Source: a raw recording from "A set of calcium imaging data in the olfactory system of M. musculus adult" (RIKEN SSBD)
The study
Two-photon GCaMP imaging of the olfactory system in living adult mice, from sensory neurons to mitral/tufted cells, comparing activity during nasal airflow and during odors at several dilutions.

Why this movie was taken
It is one trial of a concentration series that also includes blank trials and other mixtures. The mouse is tracheotomized, with artificial sniffing at one cycle per 0.6 s (inferred). The indicator is GCaMP3 (brighter when calcium rises) in olfactory bulb mitral/tufted cells, probably their dendrites in glomeruli (inferred). The odor is a mixture containing valeraldehyde, 1:8100 (read from the file label; proportions unknown). Both panels show the same 509 x 24 µm strip, 0.66 µm per pixel, enlarged 3x. Top: fluorescence in gray, lightly smoothed. Bottom: dF/F against the mean of 48-53 s, blurred by 4 µm: black no change, red +30%, yellow +80%, white +150% or more, blue -25%, cyan -50%. The 207 frames are 0.106 s apart, each the mean of 3 scans, covering 48.0-69.8 s of a 73 s recording. Stimulus times are not recorded; odor onset near 55 s is inferred from sampled trials of the series. No motion or bleaching correction; detector offset not subtracted.

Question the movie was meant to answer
Does calcium in the strip change during this odor trial, and if so where, when and in which direction?

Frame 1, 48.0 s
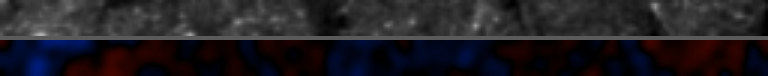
The strip probably crosses several glomeruli of the olfactory bulb, where mitral and tufted cells spread dendritic tufts to collect input from sensory axons. The finely textured, speckled patches fit GCaMP3-filled neuropil, and the dark gaps between them are probably glomerular borders or blood vessels. In the mouse bulb generally, each glomerulus receives axons from sensory neurons expressing one odorant receptor. Their glutamate excites the tufts, while periglomerular and other interneurons inhibit them, so an odor can raise calcium in some glomeruli and lower it in others. Airflow alone can also drive sensory neurons, many of which are mechanosensitive, so the artificial sniff may impose a rhythm before any odor arrives. The trial asks how a dilute valeraldehyde-containing mixture changes that ongoing activity.

At 48.0 s, about 7 s before the inferred odor onset, the dendrites appear to be at rest or under airflow drive only. Calcium sits mostly close to the baseline mean, with weak patches above and below it, and no glomerulus stands out with a strong rise. The deepest dip lies near one end of the strip, beside a bright spot. These patches could be sniff-linked fluctuation, but small tissue movement or photon noise would look similar, and one frame cannot separate them.

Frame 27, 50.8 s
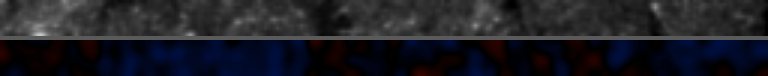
The mitral/tufted dendrites are probably being paced by the artificial sniff before any odor arrives. In the bright-spot area calcium swings about 10% above and below baseline and peaks near 48.1, 48.7, 49.4, 50.0 and 50.5 s, so the dip seen at 48.0 s was one trough of a cycle of roughly 0.6 s. Neuropil at the opposite end swings on much the same beat but by less than half as much, and the other territories move only a few percent. By 50.8 s most of the strip lies within a few percent of the mean, and nothing has settled higher or lower.

Airflow through the nose can open mechanosensitive channels in sensory neurons, and in rodents about half of glomeruli respond to airflow (PMC13116878). Unequal swings would then reflect how strongly each receptor type responds to the sniff. Small tissue pulsation could add to them, since the beat is shared. These swings set the background that any odor response must exceed.

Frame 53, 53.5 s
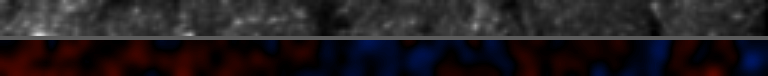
The mitral/tufted dendrites still show no lasting calcium change and keep following the sniff. The bright-spot area passes through several more cycles, rising to about 5-10% above baseline near 51.2, 51.8, 52.3, 53.0 and 53.5 s and falling 10-13% below between them. The first-odor half of the question is therefore still open: 53.5 s is simply another crest, not the start of a trend.

The territory next to the opposite end, bounded by its own two dark gaps, does the reverse, rising about 3-5% in the troughs near 52.1, 52.8 and 53.3 s. Its opposite timing is easiest to explain if glomeruli receive airflow-driven input at different phases of the sniff, as receptor types differ in how they respond to airflow. The speckles brighten and dim in place and nearly in proportion, so a focus change is a weaker explanation, though not excluded. An odor response will need to outlast one sniff cycle.

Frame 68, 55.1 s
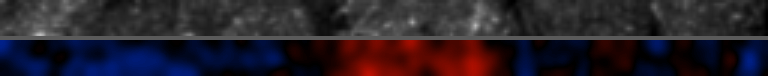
The mitral/tufted dendrites of one zone have probably begun to respond to the odor. Calcium there was near baseline at 54.8 s and slightly below at 55.0 s, but by 55.1 s it stands about 10-20% higher across nearly all the neuropil between two dark gaps, close to the inferred odor onset. This zone's own earlier sniff swings were only a few percent, and it is a different territory from the one that rose in the troughs near 52.1 s, which lies beyond its far gap. A rise that fills one compartment and ends near its borders fits shared input: sensory axons carrying one receptor type release glutamate, the tufts depolarize, and calcium enters through NMDA receptors and voltage-gated channels. The steep onset suggests many sensory neurons were recruited together, perhaps within one sniff.

The bright-spot half is slightly below baseline. Interneuron inhibition could do this, but the dip is no larger than earlier sniff troughs there. A tissue shift seems unlikely to explain such a confined rise, yet only persistence will separate an odor response from another airflow-driven or spontaneous burst.

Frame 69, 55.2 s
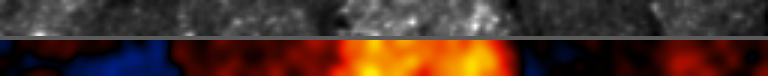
The mitral/tufted dendrites between the two dark gaps are now strongly activated. In about a tenth of a second their calcium climbs from about 13% to 57% above baseline, roughly 45-70% across the zone and far beyond the earlier swings. The neuropil itself brightens while its speckles stay in place, so tissue shift is now an unlikely main cause. Such a steep climb suggests that sensory axons are still delivering a synchronous glutamate volley, with GCaMP3's own rise time smoothing the true calcium jump.

The response falls off sharply at the far gap, as expected if input is confined to a glomerulus. The active zone spans roughly 100-120 µm and has two stronger patches, so it could be one large glomerulus or two neighbours.

Neuropil on the bright-spot side of the active zone and near the opposite end moves to about 10% above baseline, while the dim area between the bright spot and that neighbour stays about 8% below. Those changes remain close to earlier fluctuations, so neither weak recruitment nor inhibition is established there.

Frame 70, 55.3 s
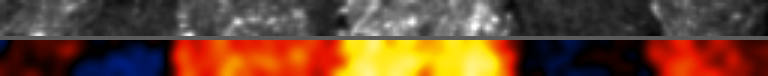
The odor response now involves several glomerular territories. Neuropil on the bright-spot side of the first active zone jumps from near baseline to very roughly 35-50% above it within a tenth of a second, and a patch toward the opposite end climbs to about 30-40%. The first zone rises further, to about 80-110%. The weak rises there at 55.2 s, which I left unresolved, were probably the start of this recruitment.

These territories lag the first by only 0.1-0.2 s, so one sniff could drive all of them. Their sensory axons may carry receptors less sensitive to the mixture, or with other preferred components, and fire later or more weakly. A smaller response also takes longer to emerge from noise.

The territory just beyond the far gap stays near baseline, which argues against excitation simply spreading outward. The slight dip near the bright spot has not deepened, so inhibition remains unproven.

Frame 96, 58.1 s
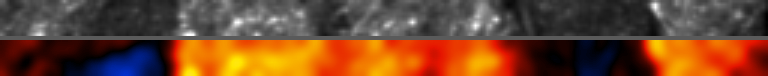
The mitral/tufted dendrites of at least four territories respond to the odor, in pulses that repeat with each sniff. The first zone peaks near 55.8 s at about 135% above baseline, and its bright-spot-side neighbour reaches about 140% only a tenth of a second later and again near 56.5 s. Both then crest about every 0.6 s, near 57.0 and 57.6 s, and lose 30-50 percentage points in the troughs between. The fall from 57.6 to 58.1 s is thus one trough, with sensory axons silent between glutamate volleys.

Under the pulses the territories diverge. Averaged over a sniff, the first zone drops from about 120% to 60% by 58 s, while its neighbour eases only to about 75-80%, and the opposite end from about 70% to 50%. The bright-spot area rises to nearly 50% at 56.2 s, beyond its earlier swings, then sinks to near baseline by 58.1 s. Sensory adaptation and GABA feedback onto axon terminals and tufts could differ between glomeruli; glutamate imaging shows that much of such adaptation already arises in the input (PMC8059884).

The dim area between the bright spot and the neighbour stays about 5-15% below baseline and nearly stops pulsing. Losing its sniff rhythm while nearby territories pulse strongly makes odor suppression of ongoing airflow-driven activity plausible.

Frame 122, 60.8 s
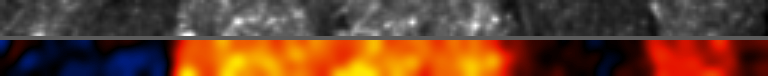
The mitral/tufted dendrites of the two main zones follow the sniff, one calcium pulse per cycle. Both crest together near 58.3, 58.8, 59.4, 60.1 and 60.7 s, and fall to about 35-50% above baseline between crests, so the drops are gaps between sensory glutamate volleys and the odor is probably still present. The first zone's crests stay near 68-72%, a steady state in which each sniff brings in about as much calcium as is cleared. Its neighbour's crests slip from about 88% to 68%, so its drive is still adapting or is more strongly inhibited.

Neuropil at the opposite end pulses on the same beat but its level declines, crests falling from about 50% to 30%, probably through adaptation or stronger local inhibition of its input.

Around the bright spot, calcium slips from near baseline to about 5-10% below, with weaker sniff swings than before the odor, while the dim area beside it stays about 5-10% below and nearly flat. Both have lost airflow-driven rhythm, which fits suppressed ongoing activity better than tissue movement, because movement should not spare the rhythm elsewhere.

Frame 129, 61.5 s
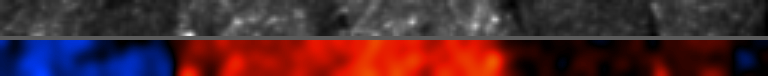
The mitral/tufted dendrites receive what looks like a last, weaker sniff volley before their odor-driven calcium collapses. After the trough at 61.0 s, with both main zones near 32-34% above baseline, the next pulse arrives on the 0.6 s beat near 61.2 s. It brings the first zone almost to its usual crest, about 63%, but its bright-spot-side neighbour only to about 47%, against 68% one sniff earlier. By 61.5 s they are near 33% and 20%. This split supports separate glomerular inputs, with sensory drive fading earlier or local inhibition stronger in the neighbour.

Neuropil at the opposite end drops from about 27% at 61.1 s to about 5%, suggesting its drive is nearly gone. Odor withdrawal at about this time would explain the shared fall, but a normal trough looks similar until the next sniff is due.

Around the bright spot, calcium reaches about 15% below baseline at 61.5 s, already as low as the deepest earlier sniff troughs. The spot dims in place along with its neuropil, so reduced ongoing activity is plausible there, through interneuron inhibition or lost airflow drive.

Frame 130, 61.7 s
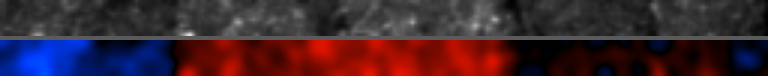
The mitral/tufted dendrites of both main zones keep losing odor-driven calcium together. In a tenth of a second the first-responding zone falls from about 33% to 21% above baseline and its bright-spot-side neighbour from about 20% to 14%. A loss this size is compatible with calcium clearance and GCaMP3 decay after the last glutamate volley, without a fresh inhibitory event. Neither zone is back at baseline, but both are already below every trough since the response began, so the drive itself is probably fading and this is more than a pause between sniffs.

Neuropil at the opposite end is within a few percent of baseline, consistent with its drive having gone.

Around the bright spot, the low deepens from about 15% to 20% below baseline, while the dim area beside it recovers slightly. The spot itself stays in place and does not dim further, so sideways movement explains this step poorly. Local interneuron inhibition or lost airflow drive remains plausible, though one step this small is weak evidence.

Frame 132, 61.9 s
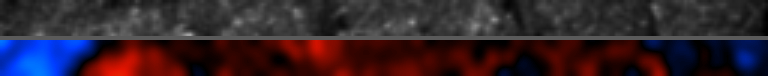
The mitral/tufted dendrites of both main zones lose most of their remaining odor-driven calcium, falling from about 21% and 14% to about 6-7% above baseline in 0.2 s. The sniff pulse due about now does not come, so sensory glutamate input has probably stopped and calcium is simply being cleared. The fall since 61.5 s runs at about 3-4 per second, within the 1-5 per second decay reported for indicators of this family (PMC4630588), so no extra process is needed.

The dim area between the bright spot and these zones does the opposite, climbing from about 9% below baseline to 16% above, with its strongest patch near 30%. It had barely pulsed while the odor was on, so this looks like the return of its sniff-driven activity as the odor leaves, perhaps freed from inhibition. Its speckles brighten in place, though a shift in focus cannot be excluded from one pulse.

Around the bright spot, the low deepens to about 25% below baseline, twice the depth of the sniff troughs before the odor. Local suppression of ongoing activity is becoming more likely there.

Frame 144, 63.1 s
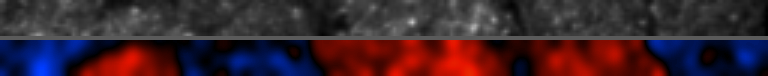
The mitral/tufted dendrites of the two main zones finish their odor-driven decline, reaching baseline by 62.1 s and staying within about 6% of it until 62.9 s with almost no sniff rhythm, probably because sensory glutamate input has ended. The first-responding zone then rises to about 18% above baseline by 63.1 s, filling the space between its gaps while its neighbour stays slightly low. A renewed volley, from residual odor or from returning airflow drive, could cause it.

The territory beyond the far gap, quiet during the odor, climbs as the main zones fall and holds about 15-20% above baseline. It shows no such rise in the blank trial, so release from lateral inhibition or delayed sensory input is more likely than drift. The dim area beside the bright spot peaks near 61.9, 62.5 and 63.1 s, one pulse per sniff, much as it does without odor.

Around the bright spot, calcium falls to about 33% below baseline at 62.2 s and stays more than 20% below for about a second, far deeper than any earlier trough, then eases to about 12% below. The blank trial has no comparable low. Suppression of ongoing activity is therefore likely, whether by interneurons or by reduced sensory input, and it is passing.

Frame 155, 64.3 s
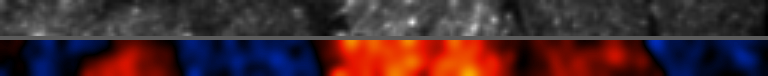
The mitral/tufted dendrites of the first-responding zone are activated again, once per sniff. Calcium falls from about 18% to 6-11% above baseline by 63.5 s, jumps to about 36% at 63.8 s, drops to about 14% at 64.1 s, then reaches about 37% at 64.3 s. The 63.1 s rise was therefore the first of a series, with the second pulse twice as large and the third matching it. The 0.6 s spacing fits sniff-driven glutamate volleys, with residual odor, restored airflow drive or a rebound after inhibition supplying them. The bright-spot-side neighbour stays about 5-8% below baseline and almost flat, so the renewed drive is selective.

The territory beyond the far gap does the reverse, cresting near 25% when the first zone is low and easing to about 15% when it is high. It already ran out of step with the first zone before the odor, so a different sniff phase is the simplest explanation; alternating inhibition is another.

The bright-spot area swings from about 23% below baseline to 4% below on the first zone's beat. Speckles in each territory brighten and dim in place and nearly in proportion to their surroundings, and the neighbour hardly pulses, so pulsatile refocusing is unlikely to drive the rhythm.

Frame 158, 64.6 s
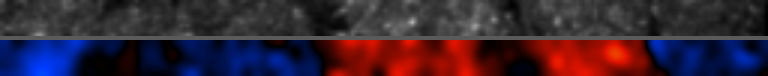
The mitral/tufted dendrites of the first-responding zone come down from their third late burst, calcium falling steadily from about 37% to 18% above baseline in 0.3 s. A pause between sniff-driven glutamate volleys, followed by calcium clearance, fits this half-cycle fall. Calcium so far remains above the earlier lows of about 6% and 14%, so successive volleys may be summing or the drive may be growing.

The territory beyond the far gap again does the reverse, climbing from about 14% to 23%, with one patch higher. A different sniff phase remains the simplest reading, with release from lateral inhibition possible.

The area around the bright spot drops from about 4% to 16% below baseline on the first zone's beat, and its neighbouring dim area loses its rise. Both had sniff swings of about this size before the odor, so these look like ongoing airflow-driven rhythm more than a response to the late bursts. The bright-spot-side neighbour and the opposite end stay about 8% below baseline without a clear pulse, showing no renewed excitation.

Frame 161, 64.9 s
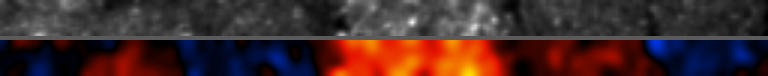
The mitral/tufted dendrites of the first-responding zone fire a fourth and slightly larger late burst. Calcium eases to about 16% above baseline by 64.7 s, then climbs within 0.2 s to about 42%, with patches above 50%. Crests near 63.1, 63.8, 64.3 and 64.9 s, of about 18, 36, 37 and 42%, make a sniff-linked rhythm very likely. The lows between them have also risen, from about 6% to 16%, so glutamate volleys are growing or summing faster than the dendrites clear calcium.

On the same beat the area around the bright spot recovers from about 16% below baseline to near it, and the dim area beside it rises to about 9%. The suppression that followed the odor has therefore largely lifted there at each crest, leaving swings much like those before the odor. The territory beyond the far gap falls again, from about 23% to 11%, keeping its opposite phase.

The bright-spot-side neighbour and the opposite end remain slightly low and nearly flat. Because they lie in the same tissue and hardly pulse, the renewed rhythm is probably neural and selective, with little contribution from tissue pulsation.

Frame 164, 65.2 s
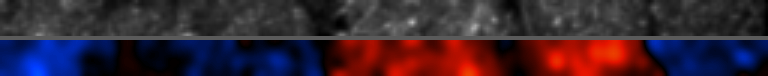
The mitral/tufted dendrites of the first-responding zone come down from their fourth late burst, calcium sliding from about 42% to 18% above baseline in 0.3 s. A lull between sniff-driven glutamate volleys, then calcium clearance, fits this half-cycle fall. Calcium is again slightly above the previous low of about 16%, which is compatible with summing volleys.

The territory beyond the far gap climbs as before, from about 11% to 24%, and now exceeds the first zone. Its crests have stayed near 23-26% for four cycles, so its drive is steady while the first zone's grows. Residual odor or airflow could be driving both territories at different sniff phases, with release from lateral inhibition another possibility.

The area around the bright spot falls from near baseline to about 16% below and the dim area from about 9% above to baseline. That low returns once per sniff and lifts again, so it is a trough of ongoing rhythm and weak evidence for inhibition. The bright-spot-side neighbour and the opposite end stay slightly low.

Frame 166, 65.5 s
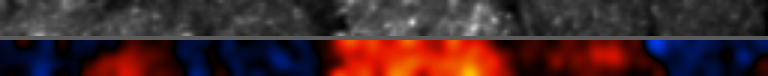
The mitral/tufted dendrites of the first-responding zone fire a fifth late burst, climbing from about 18% to 36% above baseline in 0.2 s. It arrives about 0.6 s after the last, strengthening the case for a sniff-linked rhythm. So far it is a little smaller than the fourth, about 42%, but the crest could still be to come; if it comes no higher, calcium entry and clearance may be near balance.

The territory beyond the far gap falls again, from about 24% to 12%, keeping its opposite phase through different sniff timing or inhibition.

The dim area beside the bright spot turns positive by 65.4 s, while the bright-spot area recovers mainly at 65.5 s, from about 14% to 4% below baseline. The same order, dim area slightly first, was present in the sniff swings before the odor, so these areas have probably resumed their own airflow-driven phases. The bright-spot-side neighbour and opposite end stay slightly low.

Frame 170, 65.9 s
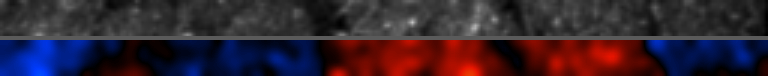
The mitral/tufted dendrites of the first-responding zone complete their fifth late burst: calcium peaks near 65.6 s at about 41% above baseline, then falls to about 16% by 65.9 s. The crest about matches the fourth and the low is slightly below the last, so this cycle shows no further growth. Calcium entering with each sniff-driven glutamate volley may be close to what is cleared, at least for this sniff.

The territory beyond the far gap rises from about 13% to 22% at 65.8 s, then eases slightly. Its crests are level or a little lower than before, so its drive is not growing.

Around the bright spot, calcium falls from baseline at 65.6 s to about 16% below, and the adjacent dim area loses its rise. This is the size and timing of a normal sniff trough there and gives no evidence of sustained inhibition. The bright-spot-side neighbour and the opposite end stay slightly low.

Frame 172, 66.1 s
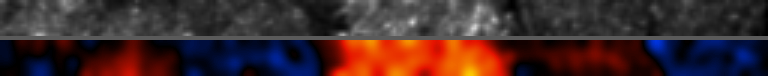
The mitral/tufted dendrites of the first-responding zone fire a sixth late burst on the same roughly 0.6 s beat, calcium climbing from about 16% to 41% above baseline in 0.2 s. A fresh sniff-driven glutamate volley fits this steep, zone-wide rise. It already matches the fourth and fifth bursts, so the late drive is holding at a plateau of about 41% per sniff.

The territory beyond the far gap again does the reverse, falling from about 17% to 7%, lower than at earlier crests of the first zone. Around the bright spot, calcium recovers from about 16% below baseline to near it; the adjacent dim area rises slightly earlier, to about 11%. Swings of this size were already present there before the odor, whereas the first zone then moved only a few percent. Its several-fold larger pulses and raised lows are therefore good evidence of renewed drive. The bright-spot-side neighbour and opposite end stay slightly low.

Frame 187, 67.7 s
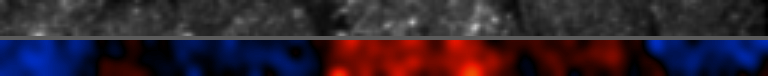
The mitral/tufted dendrites of the first-responding zone keep cycling with the sniff. Calcium falls to about 20% above baseline near 66.5 s, reaches about 46% near 66.7 s in the largest late burst so far, falls to about 21% at 67.0 s, peaks near 43% at 67.4 s, and is back near 18% at 67.7 s. The renewed drive is thus close to its height, with at most a slight decline in the eighth burst. Residual odor that is slow to clear, or restored airflow drive, could sustain such volleys.

The territory beyond the far gap still moves oppositely, but its highs shrink from about 19% to 16% and then 10%, so its drive is fading while the first zone's is not. Around the bright spot, calcium swings between about 15% below baseline and 5% above it on each sniff, close to its range before the odor. These full recoveries argue against sustained inhibition now. The bright-spot-side neighbour and opposite end stay low, showing no renewed excitation.

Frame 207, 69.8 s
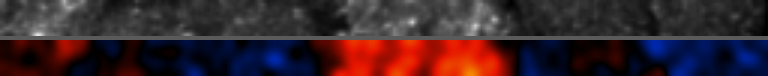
The mitral/tufted dendrites of the first-responding zone are still being activated as the record ends, but each sniff now brings in less calcium. Crests about 0.6 s apart shrink from about 38% above baseline near 68.0 s to 33, 31 and 31% by 69.7 s, against 46% at the height of the late bursts, and the lows fall from about 19% to 12%. A sensory glutamate input that slowly fades, as residual odor clears or sensory neurons adapt, would weaken the volleys in this way.

The territory beyond the far gap dwindles to within a few percent of baseline at each low and about 7-10% at its highs, so its late drive is nearly over. The bright-spot area swings with the first zone, from about 13% below baseline to 6-8% above, as it did before the odor; the suppression that followed the odor has gone. The bright-spot-side neighbour stays about 4% low and the opposite end about 8% low, both nearly flat, so the late elevation is confined largely to one previously odor-responsive zone.

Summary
Olfactory bulb glomeruli receive axons from sensory neurons sharing one receptor type. Their glutamate excites mitral/tufted dendrites, raising calcium that GCaMP3 reports, while interneurons can inhibit axon terminals and dendrites.

From 48.0 to 55.0 s, calcium rippled every 0.6 s with the artificial sniff, about 10% each way around the bright spot and a few percent elsewhere. Near 55.1 s one zone rose, and by 55.3 s its bright-spot-side neighbour and the opposite end had joined. The first zone reached about 135% near 55.8 s and the neighbour about 140% near 55.9 and 56.5 s; the opposite end reached nearly 80%, and the bright-spot area briefly almost 50%. The main zones pulsed with every sniff while their levels declined. A last pulse came near 61.2 s, and both were at baseline by 62.1 s, probably as sensory drive ended.

The bright-spot area then fell to about 33% below baseline for about a second. From 63.1 s the first zone pulsed again each sniff, cresting at 46% near 66.7 s and fading to 31%. The territory beyond the far gap rose from about 62 s, pulsed in opposite phase, then dwindled.

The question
Yes, calcium changes during this trial, mainly upward. The movie answers this clearly for the main rise: the frames from 55.1 to 55.3 s show steep increases in three territories, far beyond the earlier ripple, and the 58.1 and 60.8 s frames show that they last for seconds. The 61.9 s frame shows near-complete decline, and the 65.2 and 69.8 s frames show later elevation, mostly in the first zone. In the blank trial of the same strip no territory exceeds about 20%, and there is no late rise beyond 10% in the first zone, so both phases depend on the odor.

Decreases are smaller but present. The dim area beside the bright spot sat 5-15% low and nearly stopped pulsing during the odor, and the bright-spot area fell twice as far after it as at any time in the blank. Whether inhibition or loss of sensory drive caused this is not shown. Pulsation of the tissue is an unlikely main cause of the rhythm, because territories brighten in place and their pulses grow and vanish independently. Stimulus times remain inferred, and this is one trial.

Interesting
1. The two main zones peaked together but adapted differently: the first zone halved within two seconds and then held steady, its neighbour declined slowly, the opposite end sank throughout and the bright-spot area responded only briefly. The difference is secure; the cause is not. In related work much of this diversity already appears in glutamate input (PMC8059884). Image sensory terminals or glutamate, and block GABA receptors.

2. The first zone resumed pulsing after about a second at baseline. In the 1:300 trial it was suppressed during the odor and rebounded afterwards to about 100%; in the 1:100 trial it barely recovered. Residual odor, release from suppression or restored airflow drive could explain this. Renewed elevation is secure; its cause is open. Record odor concentration and sniff phase, and vary the sniff period.

3. The territory beyond the far gap stayed near baseline during the odor, then rose and alternated with the first zone. It was out of step with that zone before the odor too, so a different sniff phase is likely, though the rise itself could be release from lateral inhibition. Repeat trials with a calcium-insensitive marker, then silence interneurons.

